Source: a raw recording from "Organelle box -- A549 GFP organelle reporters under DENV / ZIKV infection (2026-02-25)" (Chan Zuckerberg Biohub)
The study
Live A549 human lung adenocarcinoma cells, each well carrying one GFP-tagged organelle marker, were imaged in 3D every 6 h on a spinning-disk confocal in two uninfected wells, one Dengue-virus well and one Zika-virus well.

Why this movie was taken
It is one of 9 fields from the Zika well D4 for the ATP1B3 marker, part of a collection that allows organelle reporters to be compared across infected and uninfected wells; it was not chosen for what it shows. Left: GFP-tagged ATP1B3, a plasma-membrane marker, as the archive's maximum projection. Right: label-free phase of the same field, one plane, reconstructed from brightfield. Four frames, at 0, 6, 12 and 18 h after the first; filming began a few hours after virus was added, at an unstated dose. 0.352 µm per pixel. Limits: no channel reports which cells are infected; cells can move, divide or detach unseen between frames; the projection may not span the full cell depth; GFP is shown with gamma 0.7 and fixed contrast, and the brightest parts can saturate; bleaching, drift and focus were not corrected. Fields of one well may overlap and are not independent replicates.

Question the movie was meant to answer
Do the distribution and brightness of the ATP1B3 reporter, and the shape and number of cells, change over 18 h in a Zika-exposed well, and how does this compare with uninfected wells?

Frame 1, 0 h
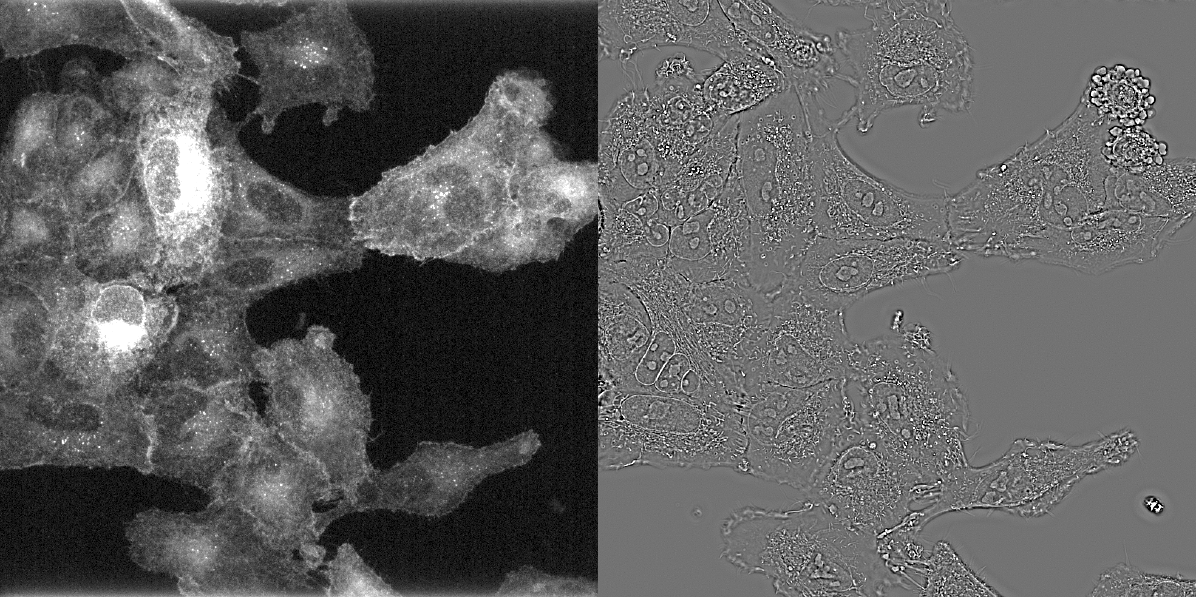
These A549 lung epithelial cells carry GFP on ATP1B3, a β subunit of the Na⁺/K⁺-ATPase. From other work, β subunits join the catalytic α subunit in the ER, help it fold and leave, and travel with it through the Golgi to the plasma membrane (PMC8192048), where the pump maintains the ion gradients that support cell volume and transport. Zika virus remodels ER membrane into replication sites, often beside the nucleus, so the experiment can ask whether a surface protein made in the ER is redistributed.

A few hours after virus addition, most cells are spread and joined in islands with open space around them, with clear nuclei and nucleoli in phase. ATP1B3 covers their surfaces and marks contacts and ruffled or spiky free edges; juxtanuclear puncta are probably endosomes, lysosomes or Golgi carriers.

Two neighbours differ: ATP1B3 rings their nuclei, fills a reticular cytoplasm and packs into a saturated mass against one side of the nucleus, which is flattened there in the lower cell. Much of their reporter therefore probably sits in ER or Golgi. Early viral remodelling could do this, but so could overexpression or β subunit lacking an α partner; nothing here identifies infection. Two adjoining rounded, heavily blebbed cells on the right-hand island could be dying, or sisters blebbing as they respread after division; one frame cannot tell.

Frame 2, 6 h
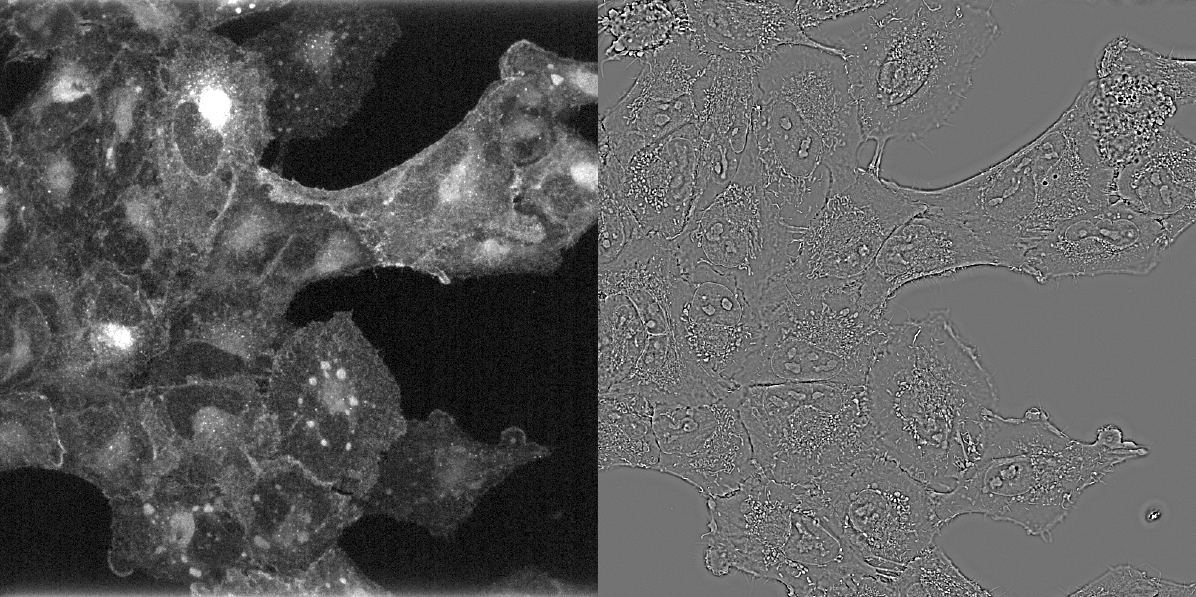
The two reporter-rich cells, apparently the same pair by their nuclei and nucleoli, have cleared much of their ATP1B3 from ER-like membranes. Their nuclear rims and cytoplasm are dimmer, and the saturated juxtanuclear mass has shrunk from about 270 to 110 µm² in the upper cell, where puncta fringe it, and from about 125 to 30 µm² in the lower. A pulse of reporter leaving the ER for the Golgi could do this, as could degradation or gathering in endosomes. Early Zika remodelling is therefore not needed to explain the initial pattern, though it is not excluded. The whole sheet has also dimmed by about a quarter, whereas four uninfected fields changed by no more than about 13% over the same 6 h, so bleaching is a poor explanation.

Several lower cells now contain round, ATP1B3-filled bodies 2–4 µm across, much larger than the earlier puncta. They cluster around nuclei rather than at free edges, so enlarged endolysosomes or vacuoles are likelier than blebs, though upper-surface blebs could look alike in projection. A second Zika field has similar bodies; the uninfected fields show none as obvious.

The cells remain motile: the right-hand island reaches farther along the main sheet, small gaps have closed, and the spindle-shaped cell has spread. A coarse granular patch now lies where the blebbed cells were. Widespread death is not evident.

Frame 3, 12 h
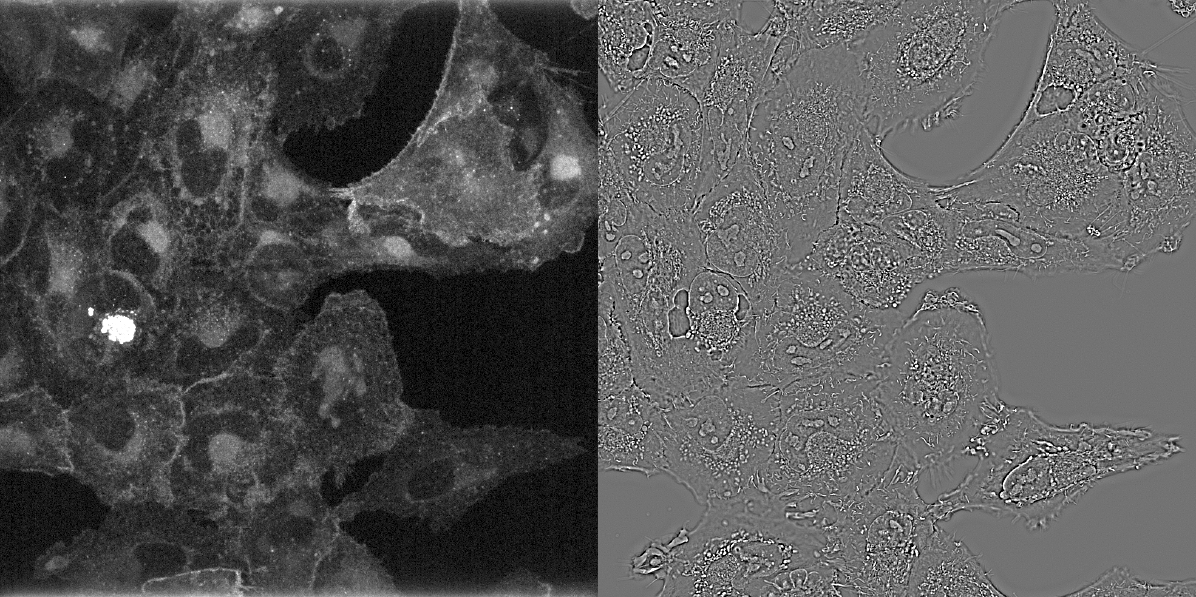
Many cells have now gathered ATP1B3 into a compact, rounded domain beside the nucleus while the diffuse signal has fallen to about half its starting level. In phase, granules ring or fill several of these domains, and some nuclei bend around them. From other work in astrocytoma cells, Zika condenses ER into a toroidal or spherical viroplasm that makes the nucleus bean-shaped (PMC8699624). These domains resemble that, but a Golgi or endosomal cluster could too; four uninfected fields show only softer perinuclear haze and no fading.

The two reporter-rich cells have diverged. The upper cell keeps only a dim patch against an indented nucleus. Its store may have been degraded or exported, though falling surface signal gives no sign of a matching gain there. The lower cell has condensed its ATP1B3 into saturated beads with outlying puncta, probably packed endolysosomes or aggregates; because GFP usually dims in acid lysosomes, impaired acidification is possible.

The large bodies in the lower cells have mostly gone, favouring transient swelling or blebs. Some cytoplasm looks foamy, and clear spaces flank the lower cell's nucleus in phase. One space carries ATP1B3 signal well above cell-free background, so it is no open gap; a vacuole or thin covering cytoplasm fits.

The right-hand island has spread and ruffles against the main sheet. The coarse granules among its cells occupy an ATP1B3-poor area with two nucleus-like outlines, perhaps the blebbed cells respread, or engulfed debris. Widespread death remains absent.

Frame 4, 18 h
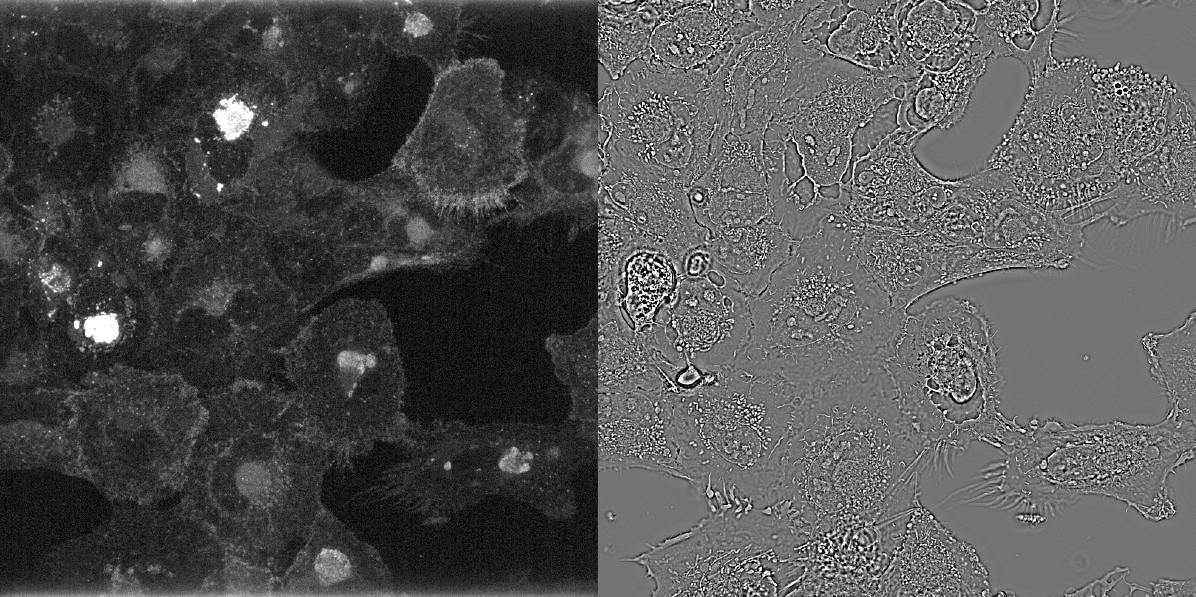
ATP1B3 is now strongly concentrated beside the nucleus in several cells while signal over the sheet and at contacts has faded to about a third of its starting level. Four uninfected fields kept about 90–115% over the same 18 h, and a second Zika field fell to under half, so routine bleaching does not explain the loss. The lower reporter-rich cell keeps its mass. The upper cell, recognizable by its two nucleoli, has built a new saturated mass with outlying puncta, so it has reaccumulated reporter inside after the earlier loss.

Bright clumps mark the central free-edge cell, the spindle-shaped cell and others. Reduced synthesis or export, increased internalization or degradation could drain the surface, while retention in remodelled ER, Golgi or endolysosomes builds the clumps. The uninfected fields form no comparable clumps, which favours an effect of infection over reporter stress alone, but only one Zika well is compared and no marker shows which cells are infected.

Clear spaces flank the upper cell; they carry ATP1B3 signal above cell-free background, fitting vacuoles or thin cytoplasm rather than open gaps. From other work, Zika can produce ER-derived vacuoles (PMC6971992). A granular cell beside the lower one has rounded up, suggesting local injury or death, although rounding for mitosis is possible. Most cells remain spread. The right-hand island cell has narrowed, and its ATP1B3-lined spikes, like the spindle cell's trailing fibres, suggest edge retraction.

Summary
A549 cells make ATP1B3 in the ER, where, from other work, it pairs with the Na⁺/K⁺-ATPase α subunit before passing through the Golgi to the plasma membrane (PMC8192048). Its distribution therefore reflects the balance of synthesis, export, endocytosis and degradation.

At 0 h most cells carried the reporter over their surfaces, contacts and ruffled edges, while two also held it in ER-like membranes and a juxtanuclear mass. By 6 h those two had cleared much of the ER-like signal into smaller masses, and several lower cells contained round, reporter-filled bodies 2–4 µm across. At 12 h these bodies had mostly gone, and many cells held a compact ATP1B3 domain beside the nucleus, which in some was bent around it; the upper reporter-rich cell had dimmed, while the lower one had condensed its reporter into saturated beads. By 18 h the upper cell had rebuilt a saturated mass, bright clumps marked several others, and diffuse signal had fallen to about a third.

The cells kept moving and closing gaps. Vacuole-like clear spaces appeared locally from 12 h, and by 18 h one granular cell had rounded up and some edges were retracting.

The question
Yes for the reporter, partly for the cells. Diffuse ATP1B3 signal fell steadily, to roughly 73%, 46–51% and 30–40% of its start at 6, 12 and 18 h, while the remainder shifted into juxtanuclear domains and clumps. A second field of the Zika well fell to 44–48% with similar bodies and domains. Four fields from the two uninfected wells ended at about 90–115% without comparable clumps, so bleaching or time in culture alone is unlikely. Saturation prevents measurement of the brightest clumps. Most cells stayed spread, with local rounding, clear spaces and retraction by 18 h. No widespread cell loss is evident, but movement across the field edges prevents a reliable net count. The change is associated with the Zika well; one such well and no infection marker cannot prove the virus caused it in any given cell.

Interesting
1. Compact ATP1B3 domains at 12 h sit where some nuclei bend, with granules in phase, resembling the juxtanuclear viroplasm that Zika builds from ER in astrocytoma cells (PMC8699624). By 18 h the central free-edge cell has a bright clump within a contorted outline. The shape is clear, the identity uncertain: trapped ER, Golgi or endolysosomes could all hold the reporter. Test: stain envelope protein or dsRNA with calreticulin, GM130 and LAMP1, including in uninfected wells.

2. Several lower cells shared large ATP1B3-filled bodies at 6 h, mostly absent at 12 h; a second Zika field had similar ones and uninfected fields none as obvious. They may be a transient pulse of endocytosis as the surface loses reporter; moderately sure they are real, unsure of their origin. Test: image every few minutes with dextran uptake and a membrane dye, using z-stacks to separate internal bodies from blebs.

3. The two blebbed cells may not have died. They gave way to a coarse granular, ATP1B3-poor area that at 12 h holds two nucleus-like outlines, as if both had respread, perhaps as sisters after division; engulfed debris remains possible. If they are living, the field offers less evidence of early death. Test: image every few minutes with a nuclear label, a caspase reporter and viral-antigen staining.

